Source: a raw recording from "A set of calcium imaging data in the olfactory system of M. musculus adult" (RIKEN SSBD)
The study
In vivo two-photon GCaMP imaging of the adult mouse olfactory system (sensory neuron cell bodies, their axon terminals in glomeruli, and mitral/tufted cells), comparing activity during nasal airflow and during odors at several dilutions.

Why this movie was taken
One of many recordings, a valeraldehyde 1:100 exposure (odor and dilution inferred from the label) in a living, tracheotomized mouse with artificial sniffing, about 0.6 s per cycle (inferred). GCaMP3 is in mitral/tufted cells, probably dendrites in glomeruli (inferred). Both panels show the same 410 x 24 µm strip, 0.66 µm per displayed pixel. Top: fluorescence (gray). Bottom: dF/F against the mean of 48-53 s; black no change, red +30%, yellow +80%, white +150% or more, blue -25%, cyan -50%. Frames are 0.104 s apart, each the mean of 3 scans, covering 48.0-75.8 s of an 81 s recording. Odor lasts 12 s; onset about 55 s is inferred from signal timing in sampled trials, not recorded. The dF/F is blurred (4 µm), detector offset is not subtracted, and motion and bleaching are uncorrected. No breathing trace.

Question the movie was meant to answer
Does mitral/tufted calcium signal change around the odor period, where in the strip, and with what relation, if any, to the sniff cycle?

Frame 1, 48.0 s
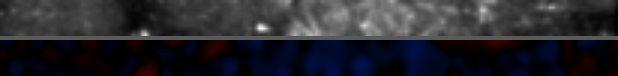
Mitral and tufted cells, the output neurons of the olfactory bulb, are at rest before the odor, in a mouse whose nasal airflow is set by artificial sniffing. Each typically sends one apical dendrite into a single glomerulus, where its tuft receives glutamate from sensory axons that share one odorant receptor; periglomerular and other local interneurons shape that input. Depolarization and spiking let calcium into the dendrites, and GCaMP3 brightens with a lag of tenths of a second. Airflow alone can drive these cells, since sensory neurons in other work respond to mechanical as well as chemical stimuli. Valeraldehyde will test which glomerular territories are excited or suppressed, and whether they follow the roughly 0.6 s sniff.

The brightest, most textured stretch, right of centre, is probably glomerular neuropil packed with labelled dendrites; dimmer tissue flanks it, and the dark gap toward the left may be a vessel or unlabelled tissue. Compact bright spots could be cell bodies or thick dendrites. Calcium in the textured stretch sits slightly below its own pre-odor mean, while the flanks show only scattered small deviations. That shared dip may be the trough of a sniff-driven rhythm, but one frame cannot separate this from slow drift or slight tissue movement.

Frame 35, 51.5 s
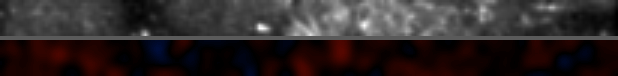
The mitral and tufted dendrites are at rest but not silent: before any odor, their calcium already rises and falls once per artificial sniff. GCaMP3 in the textured, probably glomerular stretch peaks about 5-10% above baseline every 0.6 s and dips about 7-11% below between, six times by 51.5 s, with no lasting shift in its mean. Airflow alone is the likeliest drive. Sensory neurons lock to the sniff without odor, at least partly through mechanosensation (PMC7378796).

The near and far halves of the stretch rise together, as does the tissue beyond. The dim tissue between the stretch and the dark gap swings far less, and that across the gap hardly at all, so glomeruli probably differ in airflow sensitivity. Within the stretch, dim and bright parts brighten by similar fractions, every part rises at each peak, and displacement is only about 0.1 µm. Movement or refocusing is therefore a poor explanation, although no breathing trace confirms that the 0.6 s cycle is the sniff.

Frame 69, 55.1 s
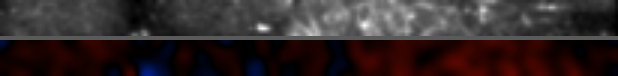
The mitral and tufted dendrites keep following the sniff at rest, and nothing separates an odor response from that background up to 55.1 s. Calcium in the textured stretch and the tissue beyond it peaks about 5-12% above baseline at 52.0, 52.6, 53.2, 53.7, 54.4 and 55.0 s, and falls to 5-10% below between peaks. The peaks do not grow, so the highs near 54.4 and 55.0 s are ordinary sniff cycles and not early recruitment by valeraldehyde.

The regularity supports phasic airflow input renewed at each sniff, with dendritic calcium and the indicator recovering in between. A drifting network state would not reset so regularly. The dim territory between the stretch and the gap shows only a few percent of the same rhythm, and the tissue across the gap even less. The local decrease beside the dark gap accompanies dimming of a bright spot cut by the strip edge, so slight tissue movement is likelier there than inhibition.

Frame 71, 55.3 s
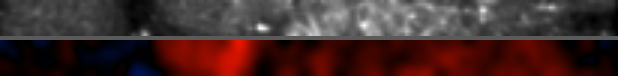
The first discrete response appears: mitral and tufted dendrites in the dim territory between the dark gap and the compact bright spot take up calcium together. GCaMP3 there is at baseline at 55.2 s, then one frame later averages about 20% above it, strongest on the side toward the bright spot. The territory is about 60 µm wide at half height, within the range of a glomerulus cut off-centre (median diameter about 78 µm in the mouse, PMC12686850), and ends abruptly at both edges. Tissue across the gap does not join, so a shared focus shift is unlikely. Valeraldehyde-sensitive sensory axons have probably begun releasing glutamate onto these tufts, slightly before the indicator shows it, though a single frame cannot establish a sustained odor response.

The textured stretch also breaks its rhythm. It had fallen from its sniff peak at 55.0 s and was due for a trough, but instead rises by about 10% in the same frame. Odor input probably reaches its dendrites too, much more weakly.

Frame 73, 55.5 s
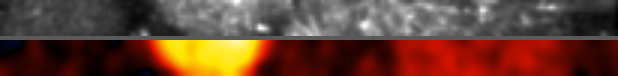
The mitral and tufted dendrites in the newly recruited territory are now strongly active: their GCaMP3 signal climbs from about 20% above baseline to 53%, then 80%, in 0.2 s, with no clear plateau yet. The whole width rises almost together, and a textured mesh of processes emerges from the formerly dim tissue behind a rounded outline that narrows across the strip, strengthening the case for one glomerulus cut near its margin. Such unity fits shared receptor input, probably valeraldehyde-driven, and sister dendrites excite one another within a glomerulus in other work. GCaMP3 smooths the underlying burst, so firing probably rose faster than this.

The compact bright spot beside it brightens by only a few percent, so it probably belongs to another unit or has little indicator range left. The far half of the textured stretch reaches about 20%, nearly twice its earlier sniff peaks, whereas the near half stays within its usual 8-12% peak range. The two halves therefore probably differ in odor input, although they share the airflow rhythm.

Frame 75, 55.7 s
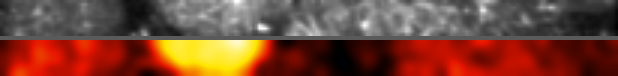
A second group of mitral and tufted dendrites, across the dark gap, is now recruited about 0.3 s after the first. Their calcium goes from near baseline at 55.5 s to about 17% above it one frame later, then 27%, with small spots brightening in the formerly dim tissue. This far exceeds that flank's earlier fluctuations, so it is probably another valeraldehyde-sensitive glomerulus with weaker or later input. In other work, onsets in interneurons of different glomeruli spread over about 150 ms (PMC6397951), so a 0.3 s delay is long and slower local excitation could contribute.

The first glomerulus has stopped its fast climb, peaking near 93% at 55.6 s and easing to 87%. The burst from this sniff has probably ended or slowed, perhaps through periglomerular inhibition, while slow GCaMP3 decay keeps the signal up.

The far half of the textured stretch peaks near 26% at 55.6 s and slips back, while the near half stays at 5-10%, no more than its ordinary sniff peak. These differing sizes and time courses argue against one shared focus shift and favour separate glomerular units.

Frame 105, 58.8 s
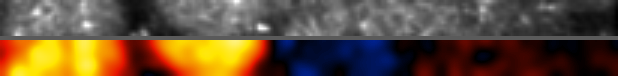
The odor response is now paced by the sniff, each cycle adding a fresh burst to raised calcium. Mitral and tufted dendrites of the first glomerulus peak at 55.6, 56.1 and 56.75 s, reaching about 120% above baseline on average and 150% in their core, then at roughly 105-115%, with troughs sinking from 90% at 56.4 s to 70% at 58.8 s. The group across the gap peaks about 0.2-0.3 s after the first in each cycle, stepping from 27% to about 60% within two sniffs and to 73% by 58.8 s. Their apparent divergence at 58.8 s is partly phase, as the first is in its trough and the second near its peak. Sensory adaptation or presynaptic inhibition could explain the first's slow decline, and cumulative recruitment the second's build-up.

The far half of the textured stretch peaks near 35% at about 56.0 s, with peaks declining to about 20% but its mean still above baseline. The near half swings from about +15% to a few percent below. Its border with the far half dips nearly 13% below, but only in sniff troughs, which is not sustained suppression.

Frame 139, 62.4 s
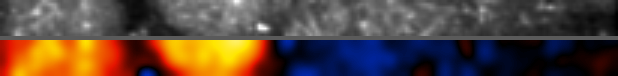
The two responding glomeruli hold a sniff-paced excitation, renewed every 0.6 s by sensory input that adaptation or inhibition probably weakens. In the first, calcium peaks decline from about 105% above baseline to 90%, and troughs from about 70% to 50%, by 62.4 s. The group across the gap keeps building until its peaks reach about 80% at 60.0-61.2 s, then drops to a peak near 56% in the last cycle. It crests about 0.3 s, half a cycle, after the first, so one is high when the other is low. Later sensory input or slower local circuits could set this delay; it need not mean that they inhibit each other.

The textured stretch cycles throughout, cresting about 0.1 s before the first glomerulus. Its near half averages a few percent above baseline and its far half about 8-13%, still weakly excited. Only the border zone between them averages slightly below baseline, by 2-4%, with deeper dips confined to sniff troughs. Such a small deficit could reflect weak inhibition, bleaching or the slight displacement of the tissue, so the case for suppression is poor.

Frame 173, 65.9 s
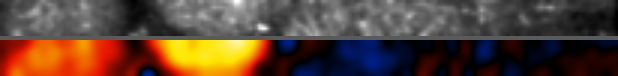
The two valeraldehyde-responsive glomeruli part company in strength while both keep following the sniff. The first repeats nearly the same calcium cycle, peaking at about 90% above baseline and falling to 51-54%, with a steady mean of 72-75%: each sniff probably still delivers enough odor to restart its mitral and tufted dendrites. The group across the dark gap fades, its mean falling from about 45% to 35% by 64.2 s and then recovering slightly to 40%, with peaks of 57% at 63.0 s, 42% at 64.2 s and 53% at 65.5 s. Because only one fades, bleaching or a shared focus change is a poor explanation; stronger adaptation or inhibition of that unit's sensory input is a better guess.

The textured stretch is not steadily suppressed. Its near and far halves crest about 10-20% above baseline at each sniff and average 3-10% above it. Their border dips to about 14% below baseline in the trough at 63.0 s, but averages only 1-3% below through 64.8 s and about 1% above after that.

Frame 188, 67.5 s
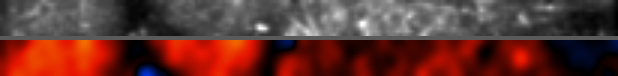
The sniff rhythm continues in all three territories, each at its own delay, until the first glomerulus loses its drive near 67.5 s. The stretch rises first, cresting at about 66.2, 66.7 and 67.4 s at roughly 10-17% above baseline. Mitral and tufted dendrites of the first glomerulus begin rising one frame later and peak near 66.3 and 66.95 s at 84-89%, with troughs of 54-55%. Although the two can look opposite, the first lags by only 0.1-0.15 s. The group across the gap swings too, between about 25% and 42%, peaking at 66.6 and 67.3 s, roughly 0.3 s after the first. Odor or airflow probably reaches sensory neurons of each receptor type with a different effective latency. Inhibition between units is possible but not needed to explain the sequence.

After 66.95 s the first glomerulus sinks without a new rise, to 28% by 67.5 s, although the stretch has just crested normally and the second group has had its peak at 67.3 s. Sniffing therefore probably continues without enough valeraldehyde, but one missing peak does not establish it.

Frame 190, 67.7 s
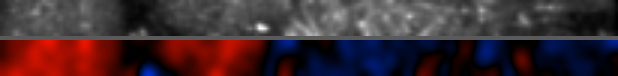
The first glomerulus misses the rise expected from its earlier rhythm, as if sniffing continues without enough odor to drive it. Its mitral and tufted dendrites fall from about 28% to 15% above baseline in 0.2 s, while the group across the dark gap slips from roughly 33% to 21%. The second group is still falling from its own peak 0.3 s after the first's, so both probably answered the same last odor-laden sniff. GCaMP3 is probably decaying after firing drops, so calcium itself may already be lower. This strengthens the case for valeraldehyde withdrawal, though one missed sniff is not decisive and adaptation could add to it.

The textured stretch falls from about +8-14% to slightly below baseline, the ordinary falling phase of its sniff cycle. It peaked on time at 67.4 s, so airflow drive continues even though the first glomerulus did not answer. That dissociation is hard to explain by a focus change shared across the strip.

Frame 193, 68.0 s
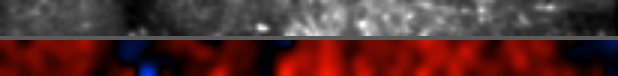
The odor-driven activity keeps fading while the sniff rhythm continues in the textured stretch. Mitral and tufted dendrites of the first glomerulus sink from about 15% to 8% above baseline, and the group across the dark gap from about 21% to 11%. This smooth decline, with a time constant near half a second in both, fits valeraldehyde withdrawal, with the slow indicator trailing the fall in firing. The first glomerulus has missed one peak; its next, which would follow the stretch's by 0.1-0.2 s, is not yet due.

The textured stretch first dips about 6-11% below baseline at 67.8 s, returns to it by 67.9 s and reaches roughly +14-20% at 68.0 s, about 0.6 s after its last high. Both halves and much of the tissue beyond join, so airflow-driven sensory input reaching several glomeruli is a reasonable guess. The near half exceeds its recent peaks of 11-14%, perhaps because odor-evoked inhibition has lifted. The fading glomeruli do not join, which weakens a shared focus artifact.

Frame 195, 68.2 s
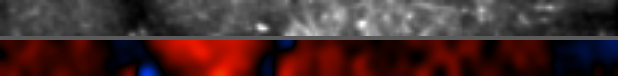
The first glomerulus is active again, answering the first complete sniff after its missed one. Its mitral and tufted dendrites lift GCaMP3 from about 8% above baseline at 68.0 s to 16%, then 22% at 68.2 s, across most of the unit and ending sharply at its borders. A fresh volley of sensory input is the likeliest cause, either residual valeraldehyde carried by the sniff, or airflow itself. Rebound after local inhibition is also possible.

The textured stretch holds near +13-20% at 68.1 s, then falls to about +6-12%. The first glomerulus thus peaks 0.1-0.2 s after it, as if the two share a sniff but respond at different latencies; that delay also argues against a uniform focus shift. The group across the dark gap slips from about 11% to 7% without joining, as expected if its odor drive has ended. The rise is far below the 84-89% peaks of 66.3-66.95 s, so valeraldehyde withdrawal remains plausible.

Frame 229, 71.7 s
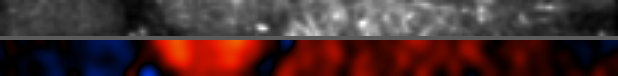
The two valeraldehyde-responsive glomeruli now differ clearly after the presumed odor end: one answers every sniff while the other has switched off. Calcium in mitral and tufted dendrites of the first glomerulus peaks at 22% above baseline at 68.2 s, grows over the next three sniffs to about 33% at 69.4-70.0 s, then peaks at 28-29%, falling to 10-15% between. Airflow or residual odor in the nose probably drives these sniff-paced volleys. Their growth over successive sniffs could mean recovery from adaptation or release from inhibition. At 71.7 s its two sides are slightly more active than its middle, perhaps because different tufts lie there.

The group across the dark gap reaches baseline by about 69.0 s and then sits 2-4% below it; lost input, lingering inhibition or bleaching could explain this. The textured stretch keeps cycling, with peaks of about 15-22% and troughs below baseline, so its mean stays a few percent above rest. Its highs at first exceed the 10-17% peaks late in the odor, as if odor-evoked restraint had lifted.

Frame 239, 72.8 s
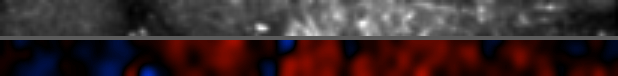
The mitral and tufted dendrites are still being paced by the sniff, more than 4 s after the presumed odor end. The textured stretch peaks near +10-17% at 71.6, 72.3 and 72.8 s and falls to about 4-8% below baseline between.

The first glomerulus also cycles, from about 28% at 71.7 s to 11% at 72.2 s, back to 27% at 72.4 s, then down to 9% at 72.8 s. Its peaks follow those of the stretch by 0.1-0.2 s. Airflow probably drives both units at different latencies, perhaps with residual odor in the first. The lag argues against one shared focus shift, though local movement could still add slightly to the signal at sharp edges.

The group across the gap stays 1-4% below baseline without a clear rhythm, so it has lost even the faint sniff-locked swing it showed before odor. Lost input or lasting inhibition would explain that better than bleaching, which would lower the signal without flattening its cycle.

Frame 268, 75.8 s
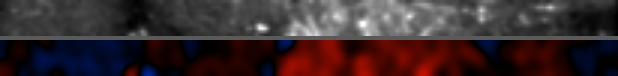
The sniff-paced rhythm continues while the first glomerulus returns toward rest. Its mitral and tufted dendrites still answer each sniff, but the calcium peaks shrink from about 19% above baseline at 73.0 s to 16%, 13%, 16% and finally 11% at 75.4 s, and the troughs reach 1-3%. The textured stretch barely weakens. Its near half peaks at 13-15% every 0.6 s and dips to 4-6% below baseline between, with the first glomerulus following each rise by 0.1-0.2 s.

Since the stretch's drive is nearly constant, the first glomerulus is losing something that the stretch never depended on. Slow clearance of residual valeraldehyde is a reasonable guess, with a smaller airflow response left behind; a fading after-effect of the odor within the bulb is also possible. The group across the gap stays 2-5% below baseline without a clear rhythm; bleaching could lower its mean, and lasting inhibition or lost input could flatten its cycle. The tissue has moved about 1 µm since the start, which accounts for the paired gain and loss at the spots beside the gap but not for the sniff rhythm.

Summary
Mitral and tufted cells send dendritic tufts into glomeruli, where sensory axons sharing one odorant receptor excite them and local interneurons restrain them. GCaMP3 reports the resulting calcium with a lag. From the start, the bright textured stretch rose and fell about 5-10% around its mean every 0.6 s, probably with each sniff; the dim territory beside it did so weakly. At 55.3 s that territory, probably a glomerulus, switched on, reaching 80% above baseline by 55.5 s and sniff peaks averaging 120% at 56.1-56.75 s. A second, across the dark gap, followed about 0.3 s later, built to peaks near 80% at 60.0-61.2 s, then faded to 40-55%. The far half of the stretch added a weak response, peaking near 35%. The first glomerulus gave twenty peaks, 55.6-66.95 s, then missed one sniff. The second reached baseline by about 69.0 s; the first resumed smaller sniff peaks, about 33% at 69.4-70.0 s, shrinking to 11% by 75.4 s.

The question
Yes: calcium changes around the inferred odor period, in two territories on either side of the dark gap, and weakly in the far half of the stretch. Twenty sniff peaks at 0.6 s match a 12 s exposure, and three other valeraldehyde trials of this field show the same. Valeraldehyde is the likely cause, but without a valve record or blank trial that remains inference. The rhythm is present before, during and after odor, at 0.60 s. It is not movement: all parts of the stretch brighten by similar fractions, displacement is about 0.1 µm, and neighbouring tissue differs. Its identity as the sniff still lacks a breathing trace. Sustained suppression of the stretch is not supported: it averages above baseline through the odor, except a border zone only 1-4% below.

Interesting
Within each odor sniff the stretch crests first, the first glomerulus 0.1-0.15 s later, and the second about 0.3 s after that, so the two responders nearly alternate. This order recurs in three other trials, so I am confident of it. Different receptor latencies, or slower local excitation and inhibition, could explain it. Imaging sensory terminals in the same glomeruli and blocking local GABA receptors would separate these.

After odor, the first glomerulus cycles more strongly than before it (about 15% against 6%), whereas the second loses its faint rhythm (3% to 1% or less). Residual odor or release from inhibition in the first, and adaptation or lasting inhibition in the second, are possible. I am confident of the change, not its cause. A blank trial and measured odor clearance would test it.

The second glomerulus's course varies between trials: it starts stronger in the others and stays near 90-100% to the end of one. Its early fade here is therefore not a fixed trait of the unit. Variable adaptation or network state may set it; repeated trials at fixed intervals would tell.

